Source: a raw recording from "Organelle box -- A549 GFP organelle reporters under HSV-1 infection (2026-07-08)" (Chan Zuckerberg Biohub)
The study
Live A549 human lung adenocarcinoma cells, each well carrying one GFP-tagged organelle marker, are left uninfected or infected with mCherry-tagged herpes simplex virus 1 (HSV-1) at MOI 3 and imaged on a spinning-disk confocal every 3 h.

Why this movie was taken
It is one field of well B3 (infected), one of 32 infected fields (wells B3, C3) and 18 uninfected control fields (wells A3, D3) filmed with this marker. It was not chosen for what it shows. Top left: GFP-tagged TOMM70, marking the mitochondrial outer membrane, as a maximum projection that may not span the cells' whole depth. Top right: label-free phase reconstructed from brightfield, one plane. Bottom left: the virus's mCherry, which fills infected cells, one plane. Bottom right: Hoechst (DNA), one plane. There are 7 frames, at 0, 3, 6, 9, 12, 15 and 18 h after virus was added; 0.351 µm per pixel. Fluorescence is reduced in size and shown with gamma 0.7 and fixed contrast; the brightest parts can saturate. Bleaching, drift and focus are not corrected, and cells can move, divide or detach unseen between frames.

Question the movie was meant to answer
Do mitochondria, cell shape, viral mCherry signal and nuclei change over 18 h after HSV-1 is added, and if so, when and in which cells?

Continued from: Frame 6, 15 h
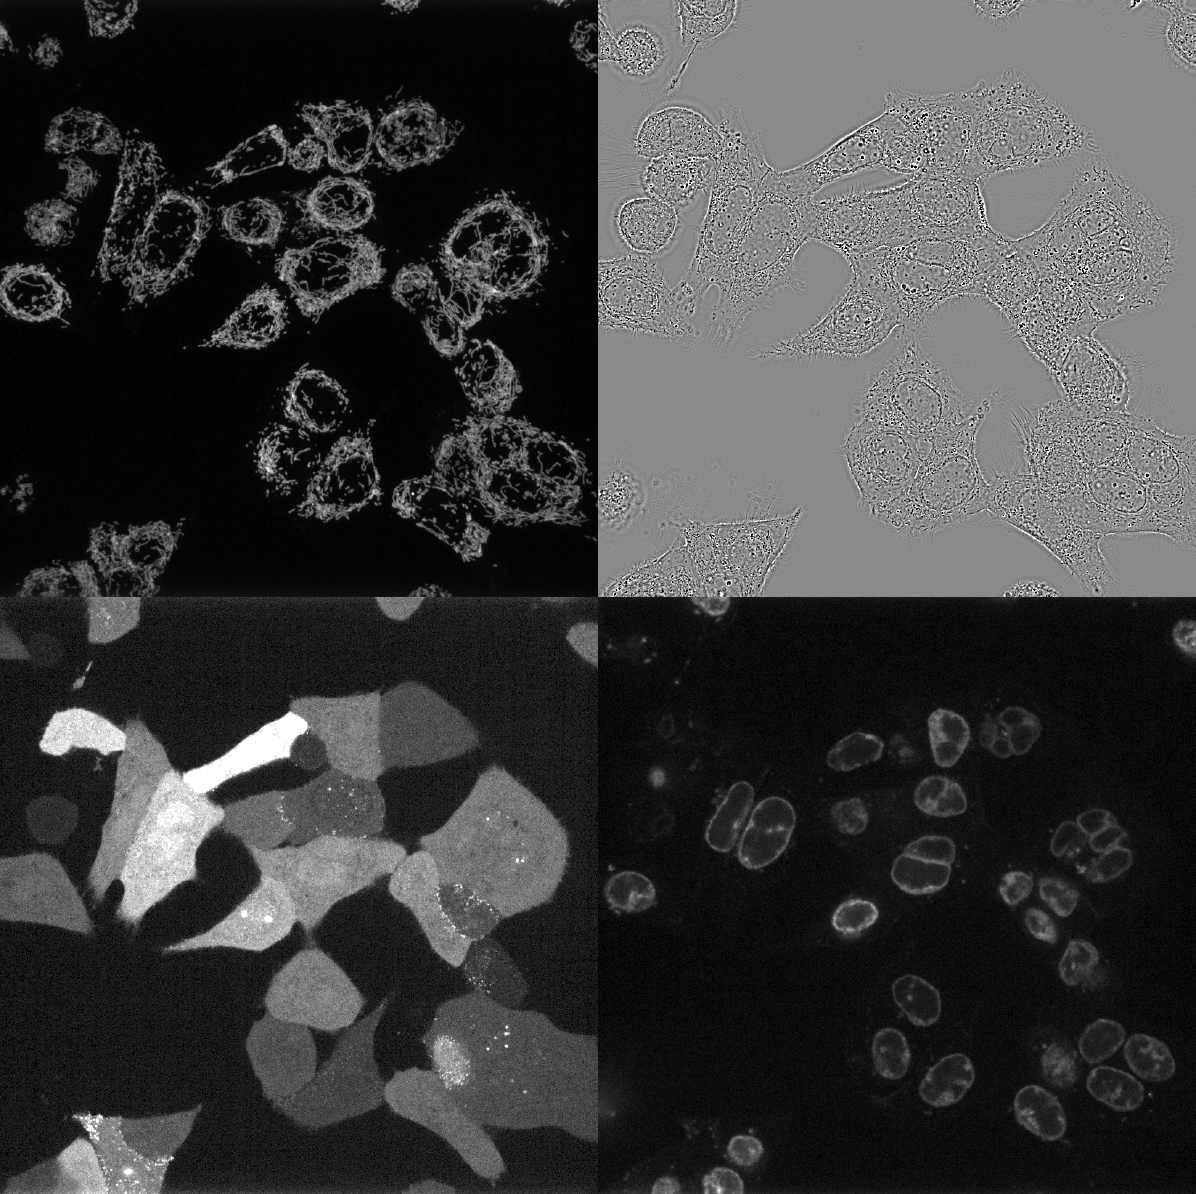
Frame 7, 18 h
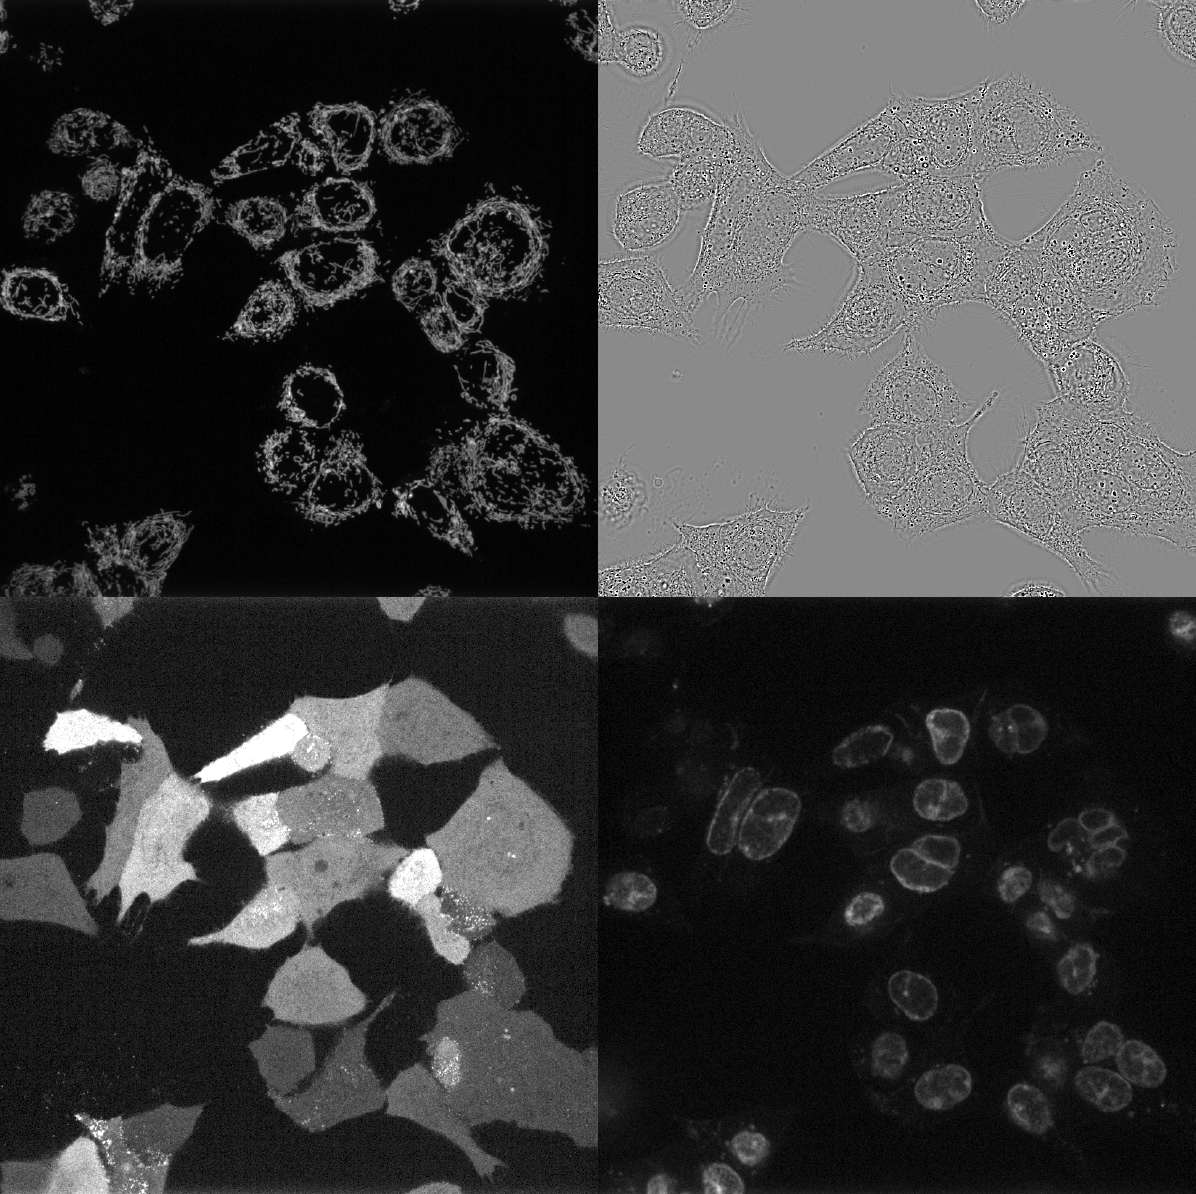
Infection is now in a late phase: slower cells catch up while several early expressers level off or dim, by nearly a third in the brighter cell of the early pair and less in the spindle. Synthesis may be slowing there, though focus could contribute. The small central cell and the upper-island neighbours brighten strongly, and the rounded cell beside the bright tapered one gains both diffuse mCherry and puncta. The small cell next to the large fused one now far outshines it behind a sharp border, so the two do not share cytoplasm.

The spindle's two large foci have given way to many small puncta. They may have dispersed or left the plane.

Mitochondria in the lower multinucleate cell are now more separate, short pieces, consistent with continuing fragmentation, while other cells keep perinuclear rings. Across the field free tips have risen again but remain rarer than in uninfected cells, so much of this is the early elongation being lost. Nuclear rims persist without further clear change.

The early pair's trailing edge has retracted into fingers, leaving fibres. No cell is dividing and about half the substrate is bare, whereas uninfected fields contain mitoses and have filled in. Yet most cells remain attached and retain mCherry, so widespread lysis has not occurred by 18 h.

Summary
HSV-1 delivers its DNA to the nucleus, where viral genes switch on in waves and growing replication compartments displace host chromatin; this sequence is known from other work. Here, A549 cells showed no viral mCherry at 0 or 3 h, though virus may already have entered. Expression appeared at 6 h, strongest in the spindle cell and one member of an adjacent pair, spread widely by 9 h and reached nearly every cell in the main island by 15 h. By 18 h late cells were still brightening while some early ones levelled off or dimmed. Hoechst rims and bands around dark nuclear interiors, probably displaced chromatin, appeared from 9 h and later spread to slower cells. Mitochondria lengthened by 3 h, before detectable mCherry, stayed tubular to 9 h, then shortened in many cells from 12 h. Meanwhile the island opened gaps and cells retracted. Multinucleate cells, probably made by fusion, appeared at the outer side and centre by 9 h and in the lower island by 12 h, with a possible further one at the upper edge. No division was seen. Most cells stayed attached.

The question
This movie answers it largely, with help from three uninfected fields and two other infected ones. All four features changed. Viral mCherry rose from 6 h and stayed at background in the uninfected fields. Nuclear remodelling is clear in early expressers at 9 h and widespread at 15 h; this is the strongest link to infection. Mitochondrial elongation at 3–9 h occurred in all three infected fields and none of the uninfected ones, matching reports of elongated, branched mitochondria in HSV-1 infection [PMC9262197]. The later shortening, seen from 12 h, varies between cells, did not track viral signal at 6 or 9 h, and did not leave the field with more free tips than uninfected cells, so it is not clearly the fragmentation reported in another cell type [PMC8609356]. Cells covered about 60% of the field at 0–6 h and 51% at 18 h, while uninfected cells multiplied and spread, so failure to grow and fill gaps goes with infection; some single retractions occurred in mCherry-dark cells and one looked reversible. With two infected wells, differences between wells remain possible. Focus, dye and bleaching limit intensity comparisons.

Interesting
1. The outer multinucleate cell gathers several nuclei inside one mitochondrial ring (9–18 h), suggesting that fusion is followed by merging of organelle systems around a shared centre. I am fairly confident of fusion, less so of active clustering. Membrane and cytoplasmic dyes, blocking antibodies to gB or gH, and microtubule disruption would test this.

2. Some small cells carry many mCherry puncta with weak diffuse signal, notably beside the outer multinucleate cell (9–18 h). They may have taken up material from neighbours or be concentrating viral protein in lysosomes. My confidence is low. Lysosome and capsid labels, plus mixing infected cells with unlabelled uninfected ones, would distinguish these.

3. Early onset did not fix later brightness: the tapered upper cell was near background at 6 h, matched the spindle and the brighter pair member at 9 h, and outshone both by 12 h. Onset and expression rate may be set separately, perhaps by genome number and host state. Confidence is moderate. Frequent imaging with genome counts per cell would test it.

